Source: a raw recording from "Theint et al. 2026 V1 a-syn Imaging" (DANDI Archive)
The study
Lewy body dementias involve alpha-synuclein aggregates in cortical neurons and impaired visual perception. Thy1-jRGECO1a mice were injected in primary visual cortex (V1) with alpha-synuclein pre-formed fibrils, which seed aggregates, or a control solution, then imaged awake through a cranial window over the following months.

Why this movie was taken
It is one of many recordings of spontaneous and visually evoked activity, not chosen for what it shows. Mouse 284, awake and head-fixed, upper layers of V1, 7 months after injection; the file does not say which injection it got. Left: jRGECO1a fluorescence, a calcium indicator that brightens when neurons and their processes fire; it does not report aggregates. Right: same field, dF/F against each pixel's 30th percentile in this clip, black 0% to white +92%; faint flickering grain is photon noise. By protocol, gratings drifting in one of 8 directions were shown to the opposite eye for 1 s, with 3 s of gray between; onset times and directions are not in the file. The clip is a 59.6 s excerpt, 0.4 s per frame (4 raw frames averaged), 1.1 µm per pixel, rigidly aligned; motion in depth remains. Bleaching is not corrected. The view may be rotated or mirrored.

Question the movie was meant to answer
Which neurons or processes in this field change their calcium signal during grating viewing, when, and how strongly?

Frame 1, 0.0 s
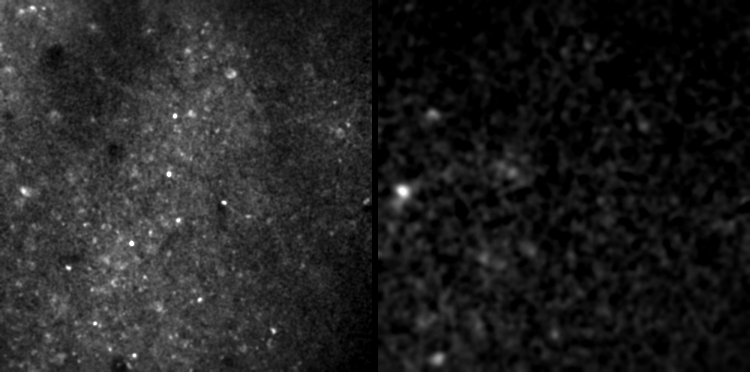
The tissue is upper-layer visual cortex, where excitatory neurons expressing jRGECO1a lie in a dense neuropil of dendrites and axons. When a neuron spikes, voltage-gated channels admit calcium, which binds the indicator and brightens it; the signal rises quickly and decays over hundreds of milliseconds, so a 0.4 s frame captures bursts rather than single spikes. In mouse V1 many such neurons prefer particular grating directions, so each stimulus should recruit a sparse, different subset, on top of spontaneous and arousal-linked firing. Alpha-synuclein seeding could alter that recruitment, but this animal's treatment is unknown and aggregates are not visible here.

At the start the network is mostly quiet. One compact, roughly soma-sized source near the edge of the field is strongly active, close to the top of the dF/F scale, with a weaker tail beside it that may be its dendrite or adjoining neuropil. Two other small sources are modestly raised, and a diffuse patch of neuropil is faintly so. Most of the small bright puncta in the raw image show no matching dF/F, so their brightness is steady, probably from autofluorescent granules or indicator-rich processes. Dark gaps are probably blood vessels, which lack indicator. Whether a grating is on cannot be told from this frame.

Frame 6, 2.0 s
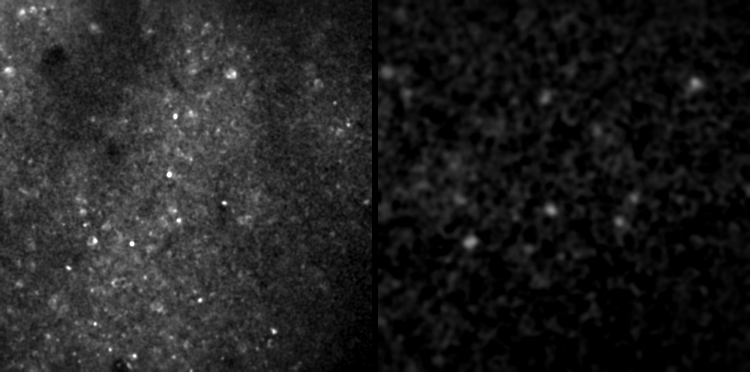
Activity passes from one small group of neurons to another, with a near-silent gap between. The strongly active cell stops bursting: its signal falls by more than half within 0.4 s and is gone by 0.8 s, as expected when calcium is pumped out and unbinds from the indicator. The faint neuropil across the field falls with it, so the opening frame probably caught the end of a shared active period rather than a quiet baseline.

From 1.2 s the neuropil recovers, first as a weak patch at one edge. One soma-sized source starts to rise at 1.6 s and strengthens by 2.0 s, joined by about half a dozen scattered sources, all moderate and none among the brightest at the start. Such sparse, near-synchronous recruitment would fit a grating onset, but spontaneous or arousal-linked input could do the same. Motion in depth might add to the diffuse rise, though it would less easily explain these separate sources.

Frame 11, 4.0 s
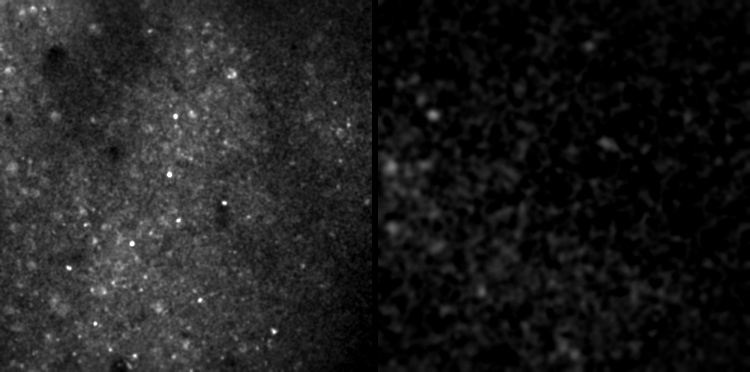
The group of neurons active at 2.0 s does not stay together. One soma-sized source is near background by 2.4 s. Another, near mid-field, stays bright through 2.8 s and has dropped by about half at 3.2 s, so it probably fired repeatedly for about a second. A few other cells rise for only a frame or two, and at 2.8 s most of the network is quiet.

The neuropil then brightens broadly at 3.2 s, with few active somata. By 3.6 s the rise is strongest toward one side, where a cell there also becomes active, and by 4.0 s the diffuse signal has mostly faded, leaving a few weak sources. A rise lasting about a second is what shared input to dendrites and axons would give, and its duration suits a 1 s grating, though arousal could also produce it. In other work, drifting gratings drive neuropil more reliably than nearby somata (PMC5519560). The fixed bright puncta keep their contrast through the rise and fall, so a shift in depth is unlikely to be the main cause.

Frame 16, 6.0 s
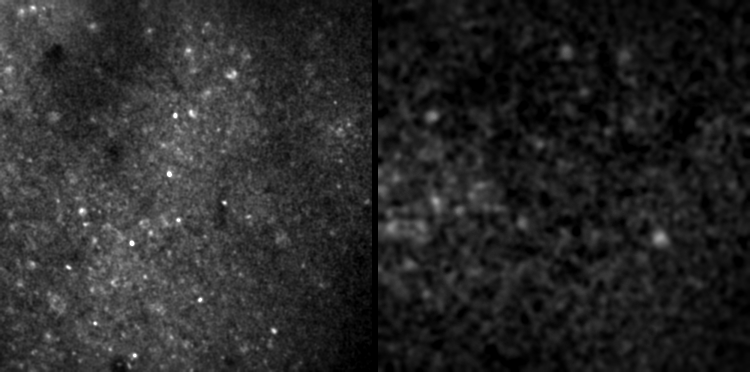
The network goes almost silent, then a few neurons become active before the wider neuropil does. By 4.8 s sources and neuropil are near background together, suggesting a lull in shared input. At 5.2 s a small source rises against this quiet, and by 5.6 s it has weakened while another, nearby, becomes the strongest. These brief, sequential signals look like short bursts in different cells, seen while the plane appears stable.

From 5.6 s the neuropil brightens across the field, and by 6.0 s it is strongest toward one side, with a new soma-sized source on the other. This rise follows the one at 3.2 s by about 2.4 s, so both cannot be responses to successive grating onsets 4 s apart; at least one probably reflects spontaneous, offset-related or arousal-linked input. At 6.0 s the stronger neuropil forms straight-edged bands along the scan, so part of it was probably a brief event caught during only part of a scan. Fixed puncta keep their contrast and place, which gives no sign of a depth shift. One source seen at 4.0 s also returns, which fits renewed firing.

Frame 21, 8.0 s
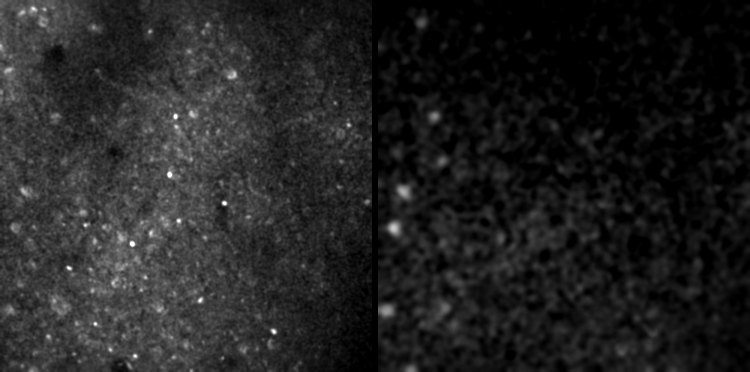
The wider neuropil quietens, then rises again as activity moves through a succession of neurons. Between 6.0 and 6.4 s the diffuse signal falls by about two thirds and its banded patches disappear. Calcium clearance can explain this: in Thy1-jRGECO1a mice the signal halves in roughly 110-180 ms (PMC6181368), shorter than one frame. One soma-sized source opposite them stays bright through 6.4 s, then fades by 6.8 s, so it probably fired for longer.

By 7.2 s several scattered sources rise with the neuropil, which peaks at 7.6 s. The strongest source is then the edge neuron that was active at 0.0 s, back at about +74%, so it has fired again; a close neighbour joins it at 8.0 s. The neuropil peak comes 4 s after the one at 3.6 s, and one cell near the same side is clearly raised at both. That spacing matches the grating cycle and makes this cell and the neuropil candidates for visual drive, though two repeats could be chance and the rise at 6.0 s lies outside the pattern.

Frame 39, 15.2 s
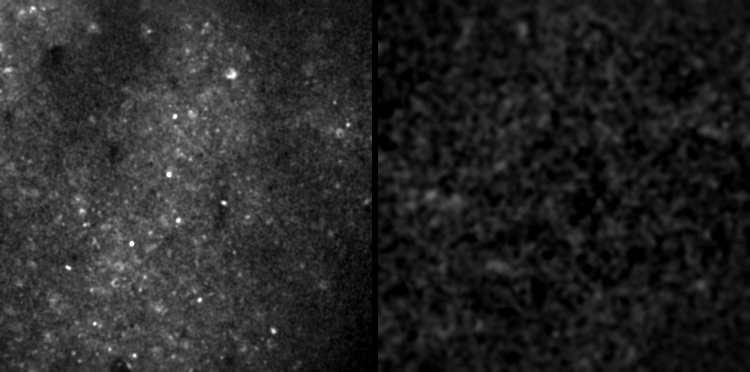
Different neurons take turns carrying the activity, and the shared neuropil rise keeps returning at the grating interval. Both edge neurons are at background by 9.2 s, when a few cells elsewhere are raised. By 10.4 s two other sources dominate. At 11.2 s the neuropil brightens across the field, more strongly than at any earlier time, with many sources raised, and it fades over the next second. The cell raised at both 3.6 and 7.6 s is active again by 12.0 s, which strengthens the case that it is visually driven.

At 12.8 s the recurrent edge neuron is bright once more, more strongly than at 8.0 s but without its former neighbour and over low neuropil, so it fires partly on its own schedule. By 13.2-13.6 s neurons and neuropil fall to background together, one of the deepest lulls so far. One cell bursts at 14.4 s, then by 15.2 s the neuropil has risen again with no strong somatic source, as incoming axonal or subthreshold dendritic activity would look. Rises at 3.2, 7.2, 11.2 and now 15.2 s are 4 s apart, so gratings probably drive them.

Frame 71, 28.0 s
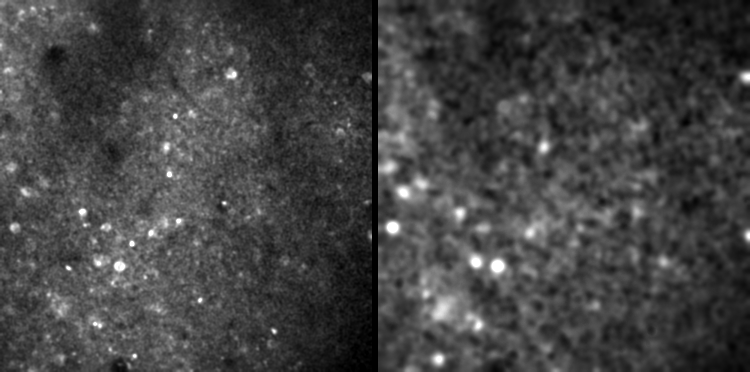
The network keeps answering at the 4 s interval, with neurons bursting in between, and then enters its broadest shared activation so far. Neuropil rises near 15.6, 19.6, 23.6 and 27.2-28.0 s, and the cell raised on earlier cycles is active at each. This regularity suggests grating drive.

Other neurons follow their own timing. Single cells burst strongly at 16.8 and 18.0 s, and several are strong together by 18.4-19.2 s. From 20.4 to 22.8 s one neuron stays between about +60% and +90%, so it probably fired repeatedly for over two seconds, while the recurrent edge neuron is also active. At 24.8 s the neuropil is near baseline while another edge cell reaches the top of the scale, so a neuron can fire hard with little sign of shared drive.

Neuropil then brightens abruptly at 27.2 s, when one source shows short arms resembling dendrites, and reaches about 24% by 28.0 s, roughly twice any earlier rise, with well over a dozen neurons raised. It starts on the grating schedule but is larger and longer, so arousal or locomotion, which raise responses during visual stimulation in other work (PMC5030095), probably adds to it. Fixed puncta hold their contrast, so a depth shift is unlikely.

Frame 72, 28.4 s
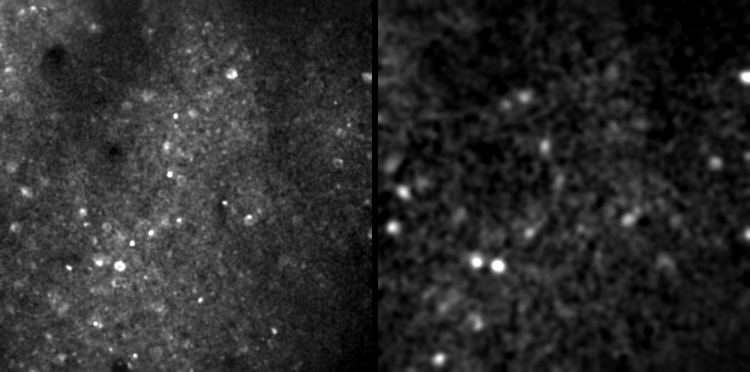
The shared activation breaks up in one frame, leaving a handful of neurons strongly active over a much dimmer neuropil. Two neighbouring sources stay near the top of the dF/F scale, as does one at the far edge, and a few others weaken only modestly. Continued firing would best explain their persistence. Many weaker sources fade with the neuropil, but several separate ones strengthen, so the active set is partly replaced. One surviving source has a thin tail, probably a dendrite or axon that stands out now the background is low.

The neuropil falls by just over half within 0.4 s. That needs nothing beyond loss of common input, since the indicator signal halves in about 110-180 ms in Thy1-jRGECO1a mice (PMC6181368); the fall is in fact slow enough that some input probably continued. One of the neighbours appears as a bright ring about 12 µm across, as expected of a firing soma whose indicator is kept out of the nucleus. Such rings are therefore a sign of activity, and the steady contrast of the fixed puncta gives no sign that the plane moved.

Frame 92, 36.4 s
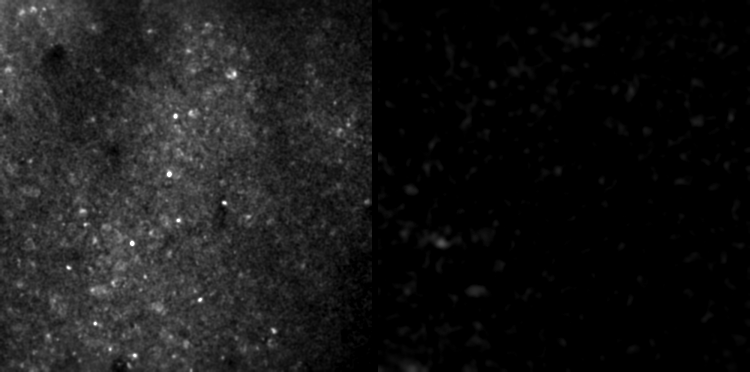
The network winds down from the shared burst, answers two more cycles weakly, and ends in a lull about as deep as the earlier ones. The two strongly active neighbours are weak but still in place at 29.6 s and near background by 31.2 s, as expected if firing stopped and calcium cleared. The neuropil rises across the field at 31.6 s, with only moderate sources, and is low again by 32.0 s.

At 33.6 s one neuron becomes the strongest source, having been weakly raised at 29.6 s and quiet between. At 34.0 s the recurrent edge neuron and another close beside it both reach the top of the scale over fairly low neuropil, the strongest firing of this stretch. This falls between the 4 s rises, so it is probably not a direct response to grating onset. A further rise at 35.6 s brings a different edge cell to about +87%.

By 36.4 s neuropil almost everywhere is at or below baseline, so shared input has lapsed. The fixed puncta keep their contrast, which makes a depth shift an unlikely cause, and bleaching is too gradual to explain such a drop since 35.6 s.

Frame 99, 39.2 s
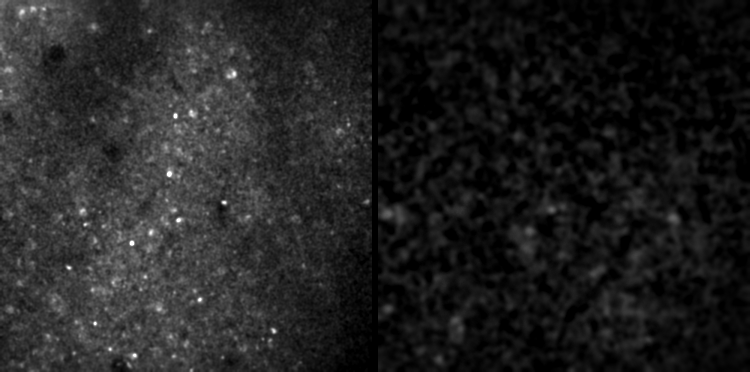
The network stays in its lull, then a few neurons fire before the neuropil recovers. At 36.8 s even the weak sources left at 36.4 s are gone, and the faint patches at 37.2 s are nearly lost again by 37.6 s, so no sustained drive has returned. By 38.4 s a handful of well-separated, soma-sized sources are raised against fairly dark neuropil, most likely brief bursts in individual cells. By 38.8 s most are fading, while one at the field's edge stays weakly raised.

At 39.2 s the order reverses: the neuropil lifts modestly across nearly the whole field with few distinct cells, and the clearest mid-field source is not one of those bright at 38.4 s. The lift comes 4 s after the rise that began at 35.2 s, on the same schedule as the earlier ones, so a grating is its likeliest cause. It recruits few local somata, so much of the signal probably lies in incoming axons and dendrites. The tissue shows no measurable change of plane as the lift begins.

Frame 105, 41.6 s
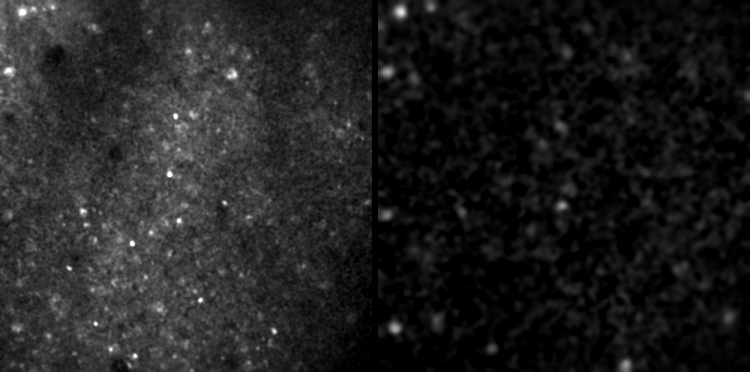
The network goes from a brief shared rise to sparse firing, then recruits a scattered group of neurons without a matching neuropil rise. The neuropil peaks at 39.6 s, 4 s after its previous peak, and is close to background by 40.8 s, fading on one side before the other, which suggests input lapsing unevenly. Two edge sources outlast the peak to 40.0 s, so they probably fired locally.

At 40.8 s one neuron bursts almost alone, brightening in the raw image too, then decays over the next two frames, as waning firing and calcium clearance would predict. A second cell fires strongly near one corner at 41.2 s, while another in the opposite corner along the same edge starts weakly and is among the strongest by 41.6 s. About ten separate sources are then raised over low neuropil. This recruitment comes about 2 s after the neuropil peak, probably during gray screen, so spontaneous or delayed activity is a likelier cause than a grating onset. The fixed puncta do not change, so depth motion is unlikely to explain these staggered rises and decays.

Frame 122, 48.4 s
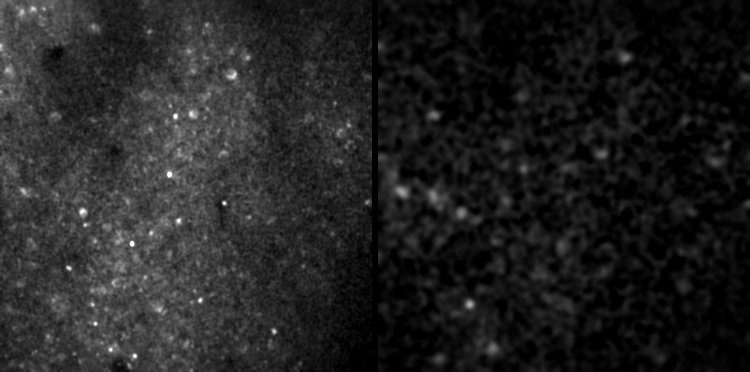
The scattered group gives way to a strong shared rise, the network falls into a lull about as deep as that at 36.4 s, and a partly familiar set of neurons then returns. At 42.0 s the neuropil brightens across the field and three cells, including the recurrent edge neuron, reach or nearly reach the top of the scale. The edge neuron is still there at 42.4 s and fades through 42.8 s. The neuropil lifts again at 43.2 s with one strong, distant cell. The first rise falls outside the 4 s grating pattern, so other shared input, perhaps arousal, probably contributes.

At 44.4-44.8 s cells and neuropil almost everywhere are near or below baseline. Activity resumes unevenly: one neuron fires at 46.0 s, and at 46.4-46.8 s an edge neuron bursts at or near the top of the scale while the neuropil stays dark, so local firing again needs little shared signal. The neuropil then rises at 47.6 s, on the 4 s schedule. By 48.4 s a short row of three sources is active, including the recurrent edge neuron, so these are partly returning cells. The fixed puncta are unchanged through the lull, so it reflects lapsed input more than a changed plane.

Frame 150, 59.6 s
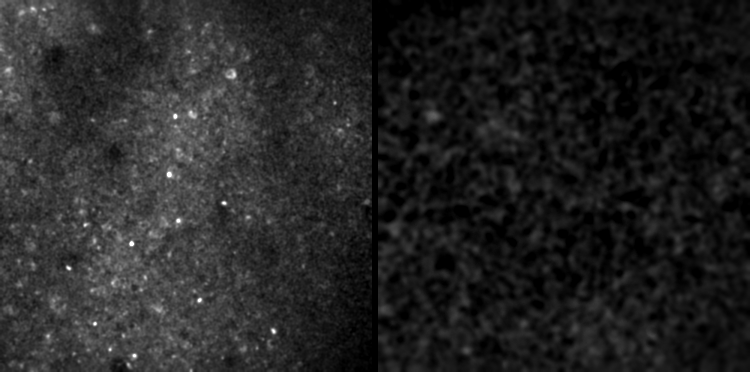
Strong firing passes among different neurons, a broader group joins, and the clip ends with neuropil rising while the somata stay quiet. One cell reaches the top of the scale at 50.4-50.8 s and another at 51.6 s, when the neuropil also rises. The neuropil collapses by 52.4 s, as loss of input and fast clearance would allow. At 53.2-53.6 s the recurrent edge neuron and its close neighbour burst together near the top of the scale. Both have largely faded by 54.4 s, when another edge cell reaches the top and brightens clearly in the raw image.

The edge neuron returns at 56.4-57.6 s beside a different neighbour, which suggests independent firing. By 57.2-57.6 s about a dozen sources are raised with the neuropil, suggesting shared input. The neuropil is at its floor by 58.4 s and recovers by 59.6 s, which argues against bleaching.

Neuropil rises at 51.6, 55.2 and 59.6 s keep the 4 s spacing seen through the clip, so gratings probably drive them. The strong bursts at 50.4, 53.2 and 57.2 s fall between them and are probably spontaneous, delayed or arousal-linked.

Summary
Upper-layer V1 neurons fire in brief bursts; calcium entering each cell brightens jRGECO1a, and in Thy1-jRGECO1a mice the signal then halves in roughly 110-180 ms (PMC6181368). Here sparse, shifting groups fire over neuropil that rises and falls partly independently. The neuropil brightens roughly every 4 s, from 3.2 s to the end, in 14 of 15 cycles. The broadest shared rise came at 27.2-28.0 s and broke up into a few strong cells by 28.4 s. Lulls were deepest at 4.8, 13.2-13.6, 36.4-37.6, 44.4-44.8 and 58.4 s.

One edge neuron, active at 0.0 s, kept returning near 8, 12.7, 18-23, 26-28, 34, 42, 48, 53 and 57 s. Fixed puncta kept their contrast within about 12%, so depth shifts large enough to explain the main rises, lulls and returning cells are unlikely; small ones remain possible.

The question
The movie answers this in part. Onset times are not in the file, but the 4 s rhythm matches the protocol. It also appears in the four other grating recordings checked, and not in a black-screen recording of the same mouse at 3 months. Onsets therefore probably fall near 3.2 s and every 4 s after. The neuropil then rises by roughly 7% of its fluorescence on average for about a second, from a few percent to about 12% depending on place. That uneven pattern argues against stray screen light as the whole cause, though a small contribution cannot be excluded.

One neuron is the clearest candidate for visual drive: it passes +30% around the expected grating in 14 of 15 cycles and averages above 40% at its peak, against about 8% between. Four more of 49 sources also rise above their surrounding neuropil at that phase, and five are relatively stronger between gratings. About one in 200 would be expected from chance alone at this threshold for each direction.

Many strong bursts are not locked. The edge neuron reaches the top of the scale (+92%, where display saturates) at 0.0, 28, 34, 42 and 53 s with no significant 4 s lock. Direction tuning cannot be read without the stimulus list, arousal cannot be separated without running data, and treatment effects cannot be judged.

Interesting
1. The edge neuron bursts about every 3-8 s, with a longer bout near 20.5-23 s, independently of the 4 s rhythm. It could be unusually excitable, driven by arousal, or tuned to some directions only. Recurrence is fairly certain, the cause is not. Aligning its trace to stimulus and running logs, with gray-screen recording, would test this.

2. Neuropil follows the grating cycle more consistently than most somata. The edge neuron fires strongly near 12.7, 34 and 53 s with limited surrounding rise, while neuropil brightens near 39.6 s with little somatic firing. Other work also finds neuropil responses to gratings more reliable than those of nearby cells (PMC5519560). Incoming axons and dendritic input probably contribute much of the shared signal. Imaging labelled thalamic or feedback axons separately would test this.

3. Many compact puncta stay bright from 0.0 to 59.6 s without matching dF/F, and one lies against a vessel-like gap. Indicator trapped in lysosomes is a good candidate, as reported in Thy1-jRGECO1a mice (PMC6181368); lipofuscin or perivascular macrophages are others. Their steadiness is clear, their identity is a guess. Spectral imaging, indicator-negative littermates, and LAMP1 and CD206 staining would distinguish these; phospho-synuclein staining would test any link to pathology.

